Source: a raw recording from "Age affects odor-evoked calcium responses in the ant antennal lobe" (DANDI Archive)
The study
The authors image odour-evoked calcium signals in the antennal lobe of living clonal raider ants (Ooceraea biroi) and ask whether odour coding differs between young, nurse-like ants (about two weeks old) and older, forager-like ants (about two months old). Ants received five general odorants, two alarm pheromones or paraffin oil solvent, with odours at 3% or 48%.

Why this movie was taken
It is one of many recordings in that collection, not chosen for what it shows. A 20-day-old worker received 48% 4-methyl-3-heptanone (alarm pheromone), triggered from 2.4 to 7.4 s. GCaMP6s in Orco-positive olfactory sensory neurons reports calcium in their axons in the glomeruli. Right antennal lobe, two-photon; up is lateral, right is anterior, though the picture may be rotated or mirrored. Top: mean of 4 planes 25-70 µm deep; bottom: mean of 4 planes 85-130 µm deep. Left: fluorescence; right: dF/F against the first 3 volumes (dark grey none, brighter a rise, black a fall). 40 volumes, 1.21 s apart, 0-47.18 s; 0.385 µm per pixel. Only 8 of 33 planes are used, so some glomeruli are missed. Planes were aligned in x and y; depth motion and bleaching remain and can cause flicker, mottling or dimming.

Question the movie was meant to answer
Does calcium in the glomeruli change around the odour stimulus, and if so where, when and in which direction?

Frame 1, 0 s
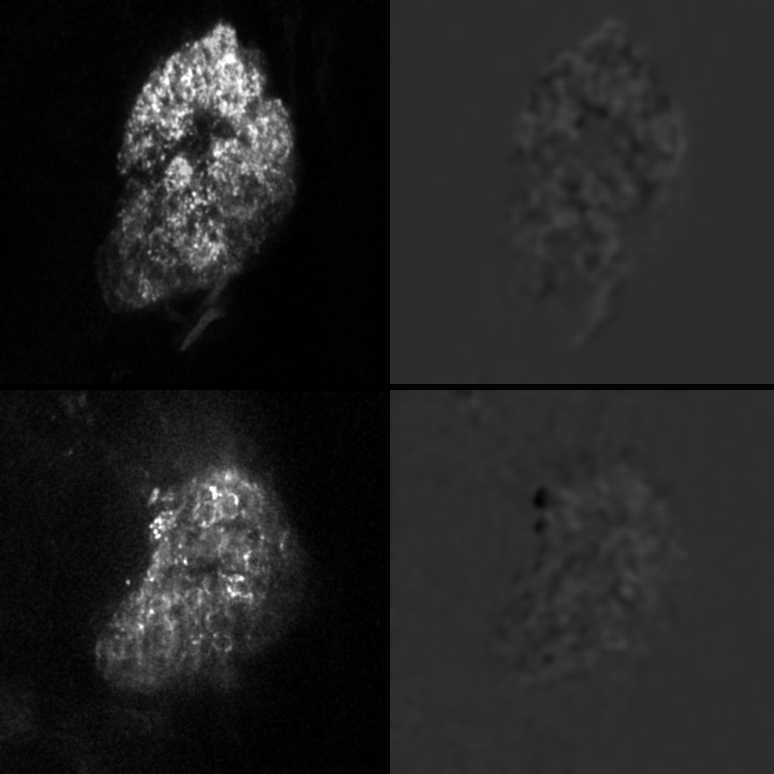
The antennal lobe is resting before the odour arrives. Olfactory sensory neurons in the antenna carry odorant receptors that pair with Orco to form odour-gated cation channels. When these channels open, the neurons fire, and spikes travelling along their axons open calcium channels at the terminals, driving transmitter release onto projection neurons and local interneurons. Here only the Orco-positive sensory axons carry GCaMP6s, so the signal reports this presynaptic input, not the lobe's output. Axons sharing a receptor generally converge on one glomerulus, so an odour's identity becomes a spatial pattern. Ants have hundreds of glomeruli, and earlier imaging in this species found that alarm pheromones activate only a few. The experiment asks which of them 4-methyl-3-heptanone recruits.

Labelled terminals fill the superficial lobe densely around a poorly labelled core, probably occupied by unlabelled tracts and neurites. The deeper neuropil is dimmer, with scattered bright puncta. This uneven resting fluorescence reflects axon density, indicator expression and basal calcium together, so bright spots are not necessarily active. No glomerulus stands out in dF/F, although this volume contributes to the baseline. The small decreases at the deep lobe's edge sit beside very bright granules and probably reflect motion rather than inhibition.

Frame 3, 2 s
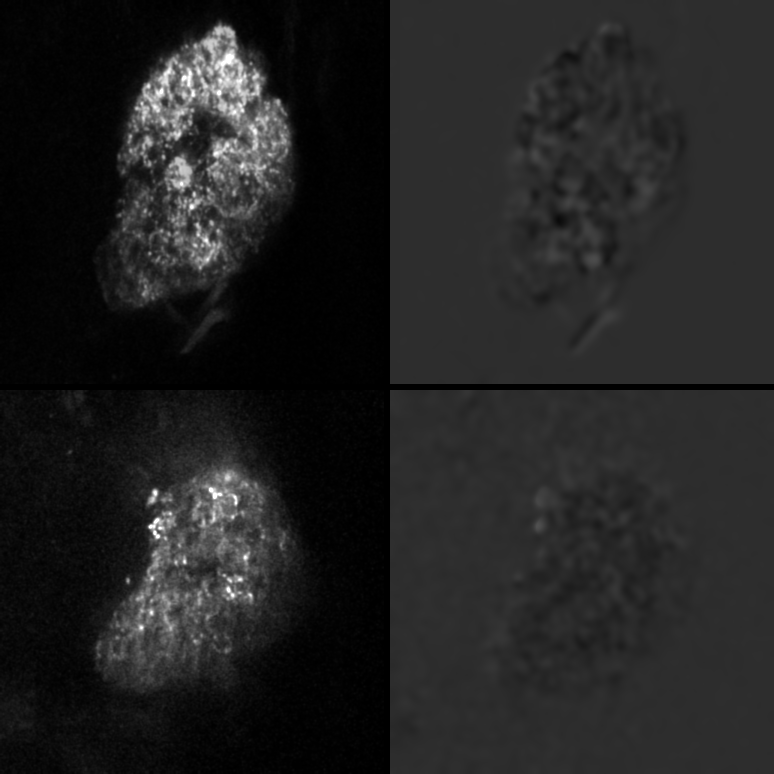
The sensory axons are still at rest: no glomerulus shows a calcium change beyond the baseline flicker. The odour valve is only now being triggered. The pheromone probably still has to reach the antenna, dissolve in the sensillum lymph and open receptor–Orco channels before spikes can load the terminals with calcium.

The faint light-and-dark mottling in the superficial lobe is finer than whole glomeruli and changes pattern from volume to volume, whereas axons sharing a receptor should brighten together across their glomerulus. A rounded glomerular outline and a second thin branch beside the fibre bundle at the lobe's base have become clearer, so the tissue has probably shifted slightly in depth. The granules at the deep lobe's edge have gone from a decrease to a slight rise, which supports motion over inhibition, although all three volumes so far define the baseline and their deviations must balance.

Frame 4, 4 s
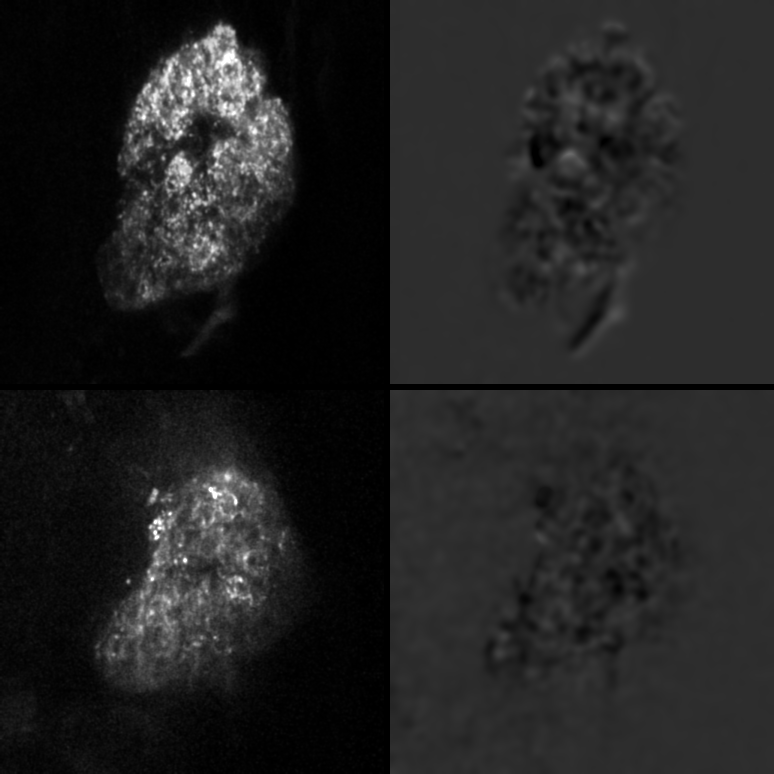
No glomerulus shows a convincing calcium response yet, although this volume falls roughly a second into the odour command. The pheromone may still be travelling to the antenna, or the first spikes may not have loaded the terminals enough for GCaMP6s, which takes a few hundred milliseconds or more to brighten. The responsive glomeruli could also lie outside the sampled planes.

The changes present fit tissue movement better. The fibre bundle at the lobe's base shows a decrease flanked by a rise along its length, as a displaced fibre would, and its second thin branch has faded again. The compact bright glomerulus near the core gains signal mainly as an arc along one rim, rather than throughout its terminals. Near it, a narrow strip at the lobe's margin darkens sharply; this is probably an edge moving out of the planes, though one volume cannot exclude a real calcium fall. The deep lobe shows only fine mottling.

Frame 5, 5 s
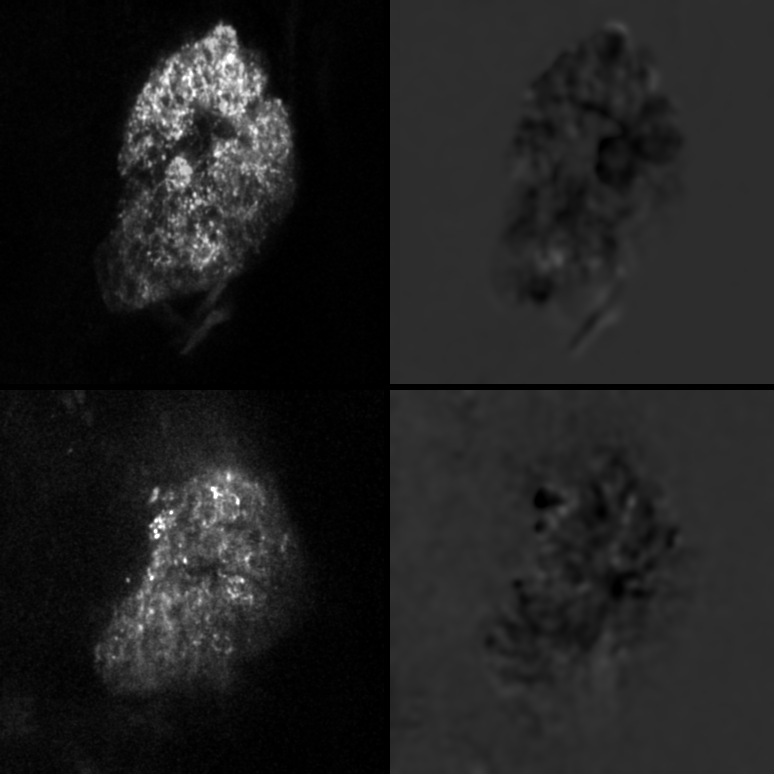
Calcium may be falling in a few groups of sensory terminals, but no glomerulus yet shows a clear rise about 2.4 s into the odour command. Beside the unlabelled core of the superficial lobe, a rounded, roughly glomerulus-sized area and its outer neighbour have lost signal together, as has a smaller patch near the lobe's base. Axons sharing a receptor could dim like this if the pheromone suppressed their firing, or if local interneurons inhibited their terminals. However, the area by the core darkens most along its rim, and much of the lobe dims slightly, so a depth shift or bleaching could contribute. The decrease needs to persist to count as a response.

Movement is clearly still present: the second branch at the lobe's base has reappeared, and the deep granules have darkened again. The marginal strip's sharp drop and the compact glomerulus's bright arc have gone, supporting motion for both. A small rise near the base is too weak and patchy to call.

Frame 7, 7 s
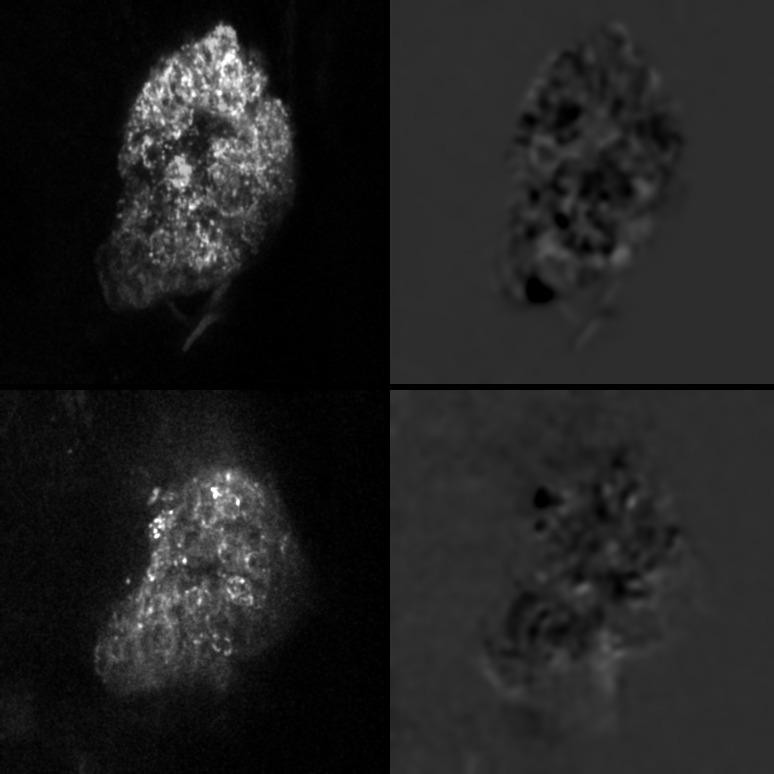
One small group of sensory terminals begins to gain calcium signal while the odour command is still on. These terminals lie at the superficial lobe's edge, where the fibre bundle meets its base. They are at rest at 5 s, about 20% above rest at 6 s and over 40% above by 7 s, when the gain forms a compact patch, although the lobe as a whole is slightly dimmer than at rest. Starting three to four seconds after the trigger is plausible for an odour response: in another ant given the same odour, clear glomerular rises at this depth began at 5-6 s. A depth shift could also add brightness here, so the rise needs to persist when the tissue moves back.

Nearer the base, the weak decrease seen at 5 s deepens to about half its resting signal. Suppressed tonic firing or local inhibition could cause that. However, the bright cluster of puncta that marked these terminals at rest disappears instead of dimming in place, and the rounded outline beside it sharpens, so drift out of the planes is likelier.

The decrease beside the core breaks into coarse mottling, and ring-like outlines sharpen in the deep lobe, both consistent with a depth shift.

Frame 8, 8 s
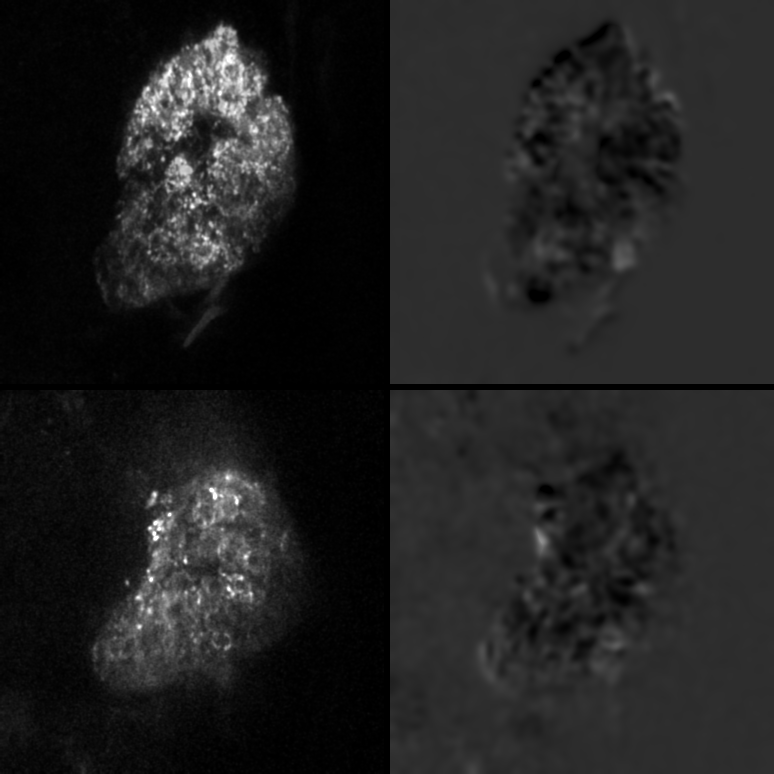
One group of sensory terminals remains a good candidate for a pheromone-evoked calcium rise. At the superficial lobe's edge, near where the fibre bundle meets its base, the compact gain that appeared during the odour command has spread without becoming brighter, about a second after the command ended. Axons sharing a receptor would load their terminals together like this. The surrounding tissue looks nearly as it did at rest in this volume, yet the patch stays over a third above rest, which favours calcium over displacement. Residual odour at the antenna could sustain it past valve closure. A weaker rise lies at a similar position in the deep lobe, but it is smaller than at 7 s.

A second rise starts here: a thin strip of terminals along the margin of the basal tip, beyond the compact decrease, is about 40% brighter than at rest, having been flat at 7 s. Its narrow shape on an outer edge makes movement a serious alternative.

The compact decrease persists but has shrunk as some of its resting pattern of puncta returns, leaving inhibition unproven. Movement is clear elsewhere: the lobe's upper margin has darkened on one side and brightened on the other, and paired rises and falls flank the deep granules.

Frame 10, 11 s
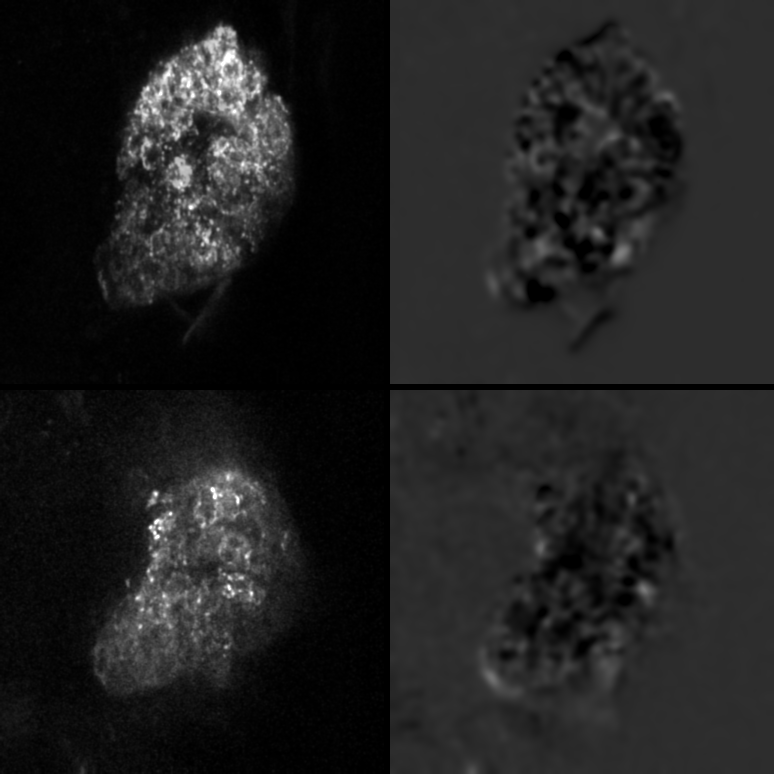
Two groups of superficial terminals now hold raised signal almost 4 s after the odour command ended. The candidate terminals at the lobe's edge brighten further to nearly 70% above rest by 10 s and stay there at 11 s, with a weaker gain along the adjacent margin. The thin strip at the margin of the basal tip reaches about 80% above rest over the same volumes. GCaMP6s usually clears within seconds, so such persistence suggests continued firing, lingering 48% pheromone, or slow calcium release; in Drosophila, odours lasting 5 s add a delayed component from internal stores in these terminals [PMC3226658]. Persistence does not argue against a response: in another ant given this odour, clear rises outlasted the command by far longer. Displaced tissue could also hold a patch bright.

Movement has grown. Coarse rises and falls break up much of both depth ranges, ring-shaped outlines emerge, and the fibre bundle dims along its length by 11 s. A patchy rise between the candidate and the compact decrease has strengthened within this mottling, so it is hard to interpret. The compact decrease has enlarged again and changed outline, leaving inhibition unproven. The deep counterpart of the candidate rise has barely strengthened.

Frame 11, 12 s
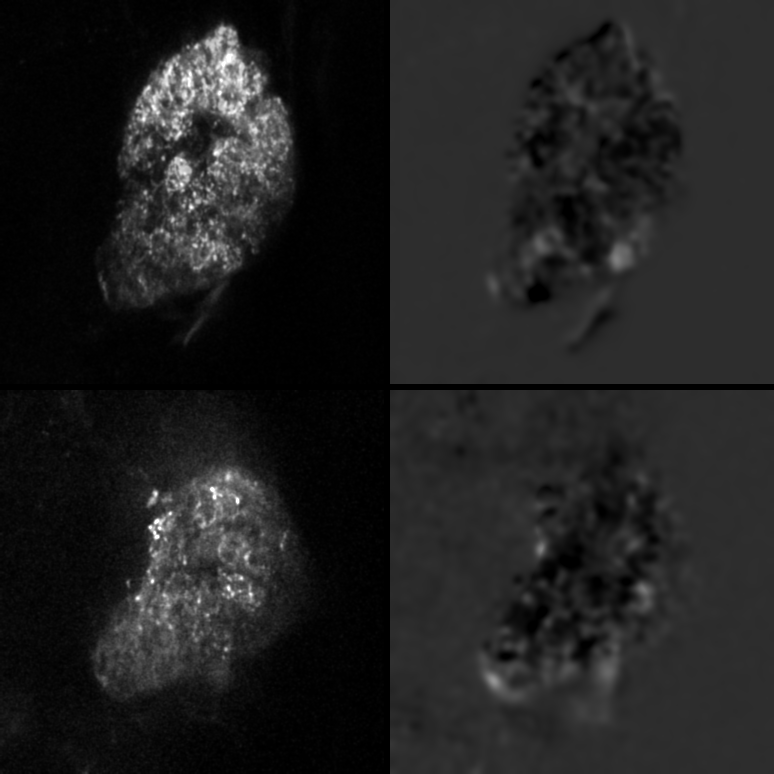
The candidate terminals at the superficial lobe's edge stay raised almost 5 s after the odour command ended, and the case that this is calcium has improved. Much of the coarse superficial mottling fades in this volume, and the pattern of terminals around the patch matches rest about as well as the resting volumes match each other. Yet the patch remains over 60% above rest and becomes rounder and more even, as expected if one glomerulus's axons were loaded together. Pure displacement should have weakened it along with the mottling. The thin strip at the basal tip also keeps its gain of about 80% through this return.

The compact decrease near the base survives as a smaller, rounder spot, although its resting puncta have only partly returned, so missing structure still explains much of it. Movement has not gone: the fibre bundle again pairs a fall with a flanking rise. In the deep lobe, the candidate's possible counterpart strengthens together with a crescent along the opposite basal edge. Two such distant sites rising in one volume, one of them as a rim, suggests a displaced boundary there.

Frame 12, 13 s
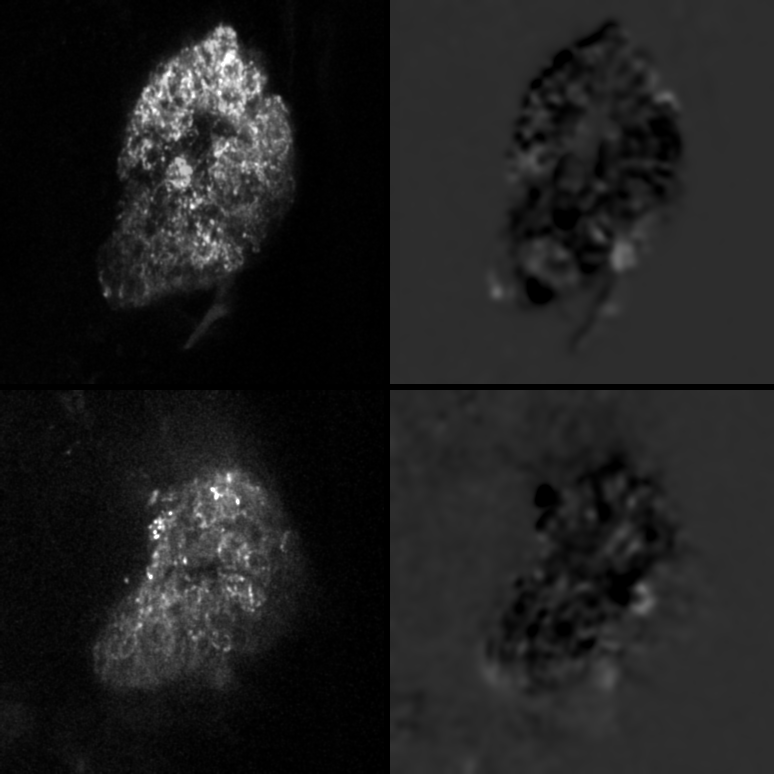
The candidate terminals at the superficial lobe's edge remain raised almost 6 s after the odour command ended. The patch becomes slightly dimmer and less even, but its surroundings dim by a similar proportion, so its excess over neighbouring tissue hardly changes. This is not yet decay after a response. A stronger decrease lies just inside it, as a shifted glomerular boundary could produce, so movement probably shapes its outline even if calcium raised its level. The thin strip at the basal tip brightens to more than twice its resting signal.

Movement has clearly returned: the fibre bundle's second branch reappears, coarse mottling spreads through the superficial lobe again, and the deep granules darken sharply. The deep crescent below that strip weakens in the same volume, so some of the strip's extra gain may be tissue sliding between depths. On the candidate's side of the deep lobe, a small rise persists, but as a hook beside a sharp fall, so it is poor evidence for activation. The compact decrease near the base has enlarged again with this motion, making drift more likely than inhibition there.

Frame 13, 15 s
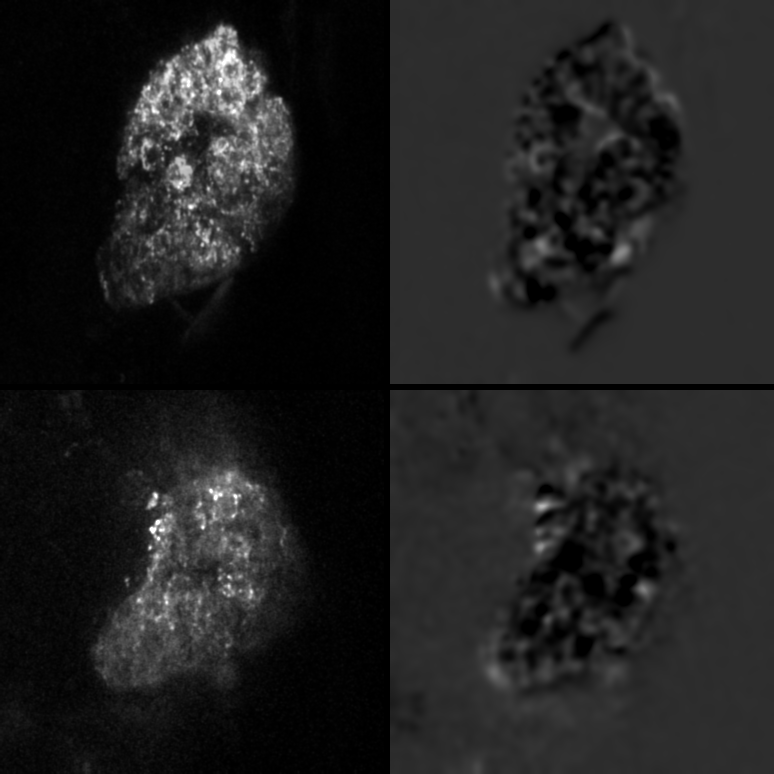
The brain has probably shifted again within the head, and this movement now complicates every calcium reading, about 7 s after the odour command ended. Muscle contraction or haemolymph pumping could drive it. The deep lobe changes most: its granules split into stacked rises and falls, as displaced bright objects would. In the superficial lobe the fibre bundle fades while its second branch reappears, and ring-like glomerular outlines sharpen as the deep ones blur, which fits planes crossing different parts of the glomeruli.

The candidate terminals at the superficial lobe's edge narrow to a smaller spot with a weaker strip along the margin, but the spot is brighter than before. This is not recovery. Movement is probably cutting the patch differently, while whatever raised these terminals persists. The strip at the basal tip falls back to about 80% above rest. The possible deep counterpart shrinks to a spot beside strong falls. The compact decrease near the base breaks into pieces, further weakening inhibition there. Broader dark patches in the deep lobe appeared within this one volume and probably reflect the same shift.

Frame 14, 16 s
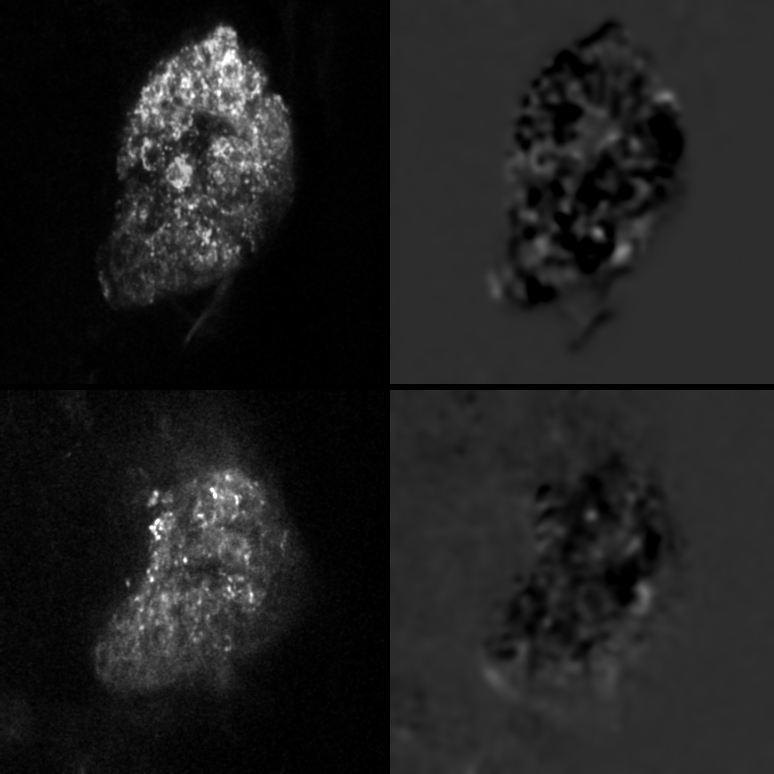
The deep lobe has moved partly back toward its earlier position, about 8 s after the odour command ended. Most of the broad deep decreases from 15 s have faded within one volume and the stacked rises and falls at the granules have weakened, which supports displacement over inhibition there. The fibre bundle at the base has sharpened again as its second branch fades.

The candidate terminals at the superficial lobe's edge stay raised as a spot about as small as before, with no clear decay. Their persistence while the tissue shifts around them keeps a calcium rise possible, but strong decreases still lie just inside and a new small bright spot has appeared among them, so a displaced boundary remains likely. The deep counterpart again forms a hook beside a sharp fall, as at 13 s. The superficial lobe has not recovered with the deep lobe: decreases have deepened along its upper margins, probably from residual depth shift plus some bleaching.

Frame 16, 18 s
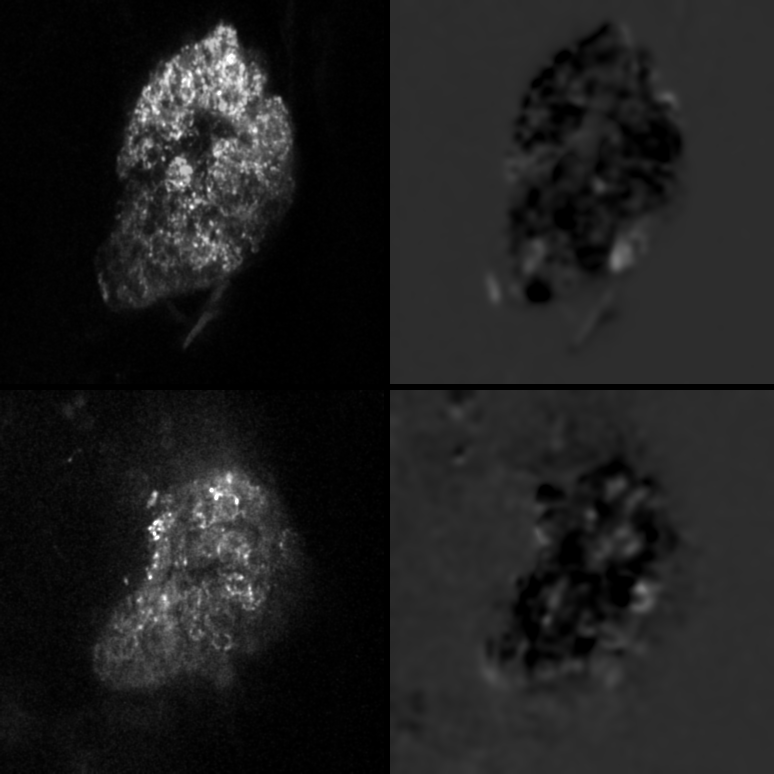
The superficial terminals move back toward their baseline planes, exposing rises that outlast the odour command by almost 11 s. Coarse mottling fades stepwise into a more even dimming, probably partly bleaching, while ring-like outlines blur. The candidate terminals at the lobe's edge reach their brightest so far at 17 s, more than 80% above rest. At 18 s the tissue around them matches its resting pattern again, yet they stay nearly 60% above rest over a broader patch. As at 12 s, this favours a sustained calcium rise, perhaps driven by lingering pheromone. The thin strip at the basal tip is also more than twice its resting brightness.

The compact decrease near the base becomes a round, sharply bounded spot and partly fills in as its resting puncta come back into view. Suppressed tonic firing could contribute, but the loss depends strongly on which terminals the planes cross.

The deep lobe moves differently: broad decreases return and ring-shaped outlines sharpen near its base. The candidate's deep counterpart remains a curved rise beside a sharp fall, still poor evidence for activation.

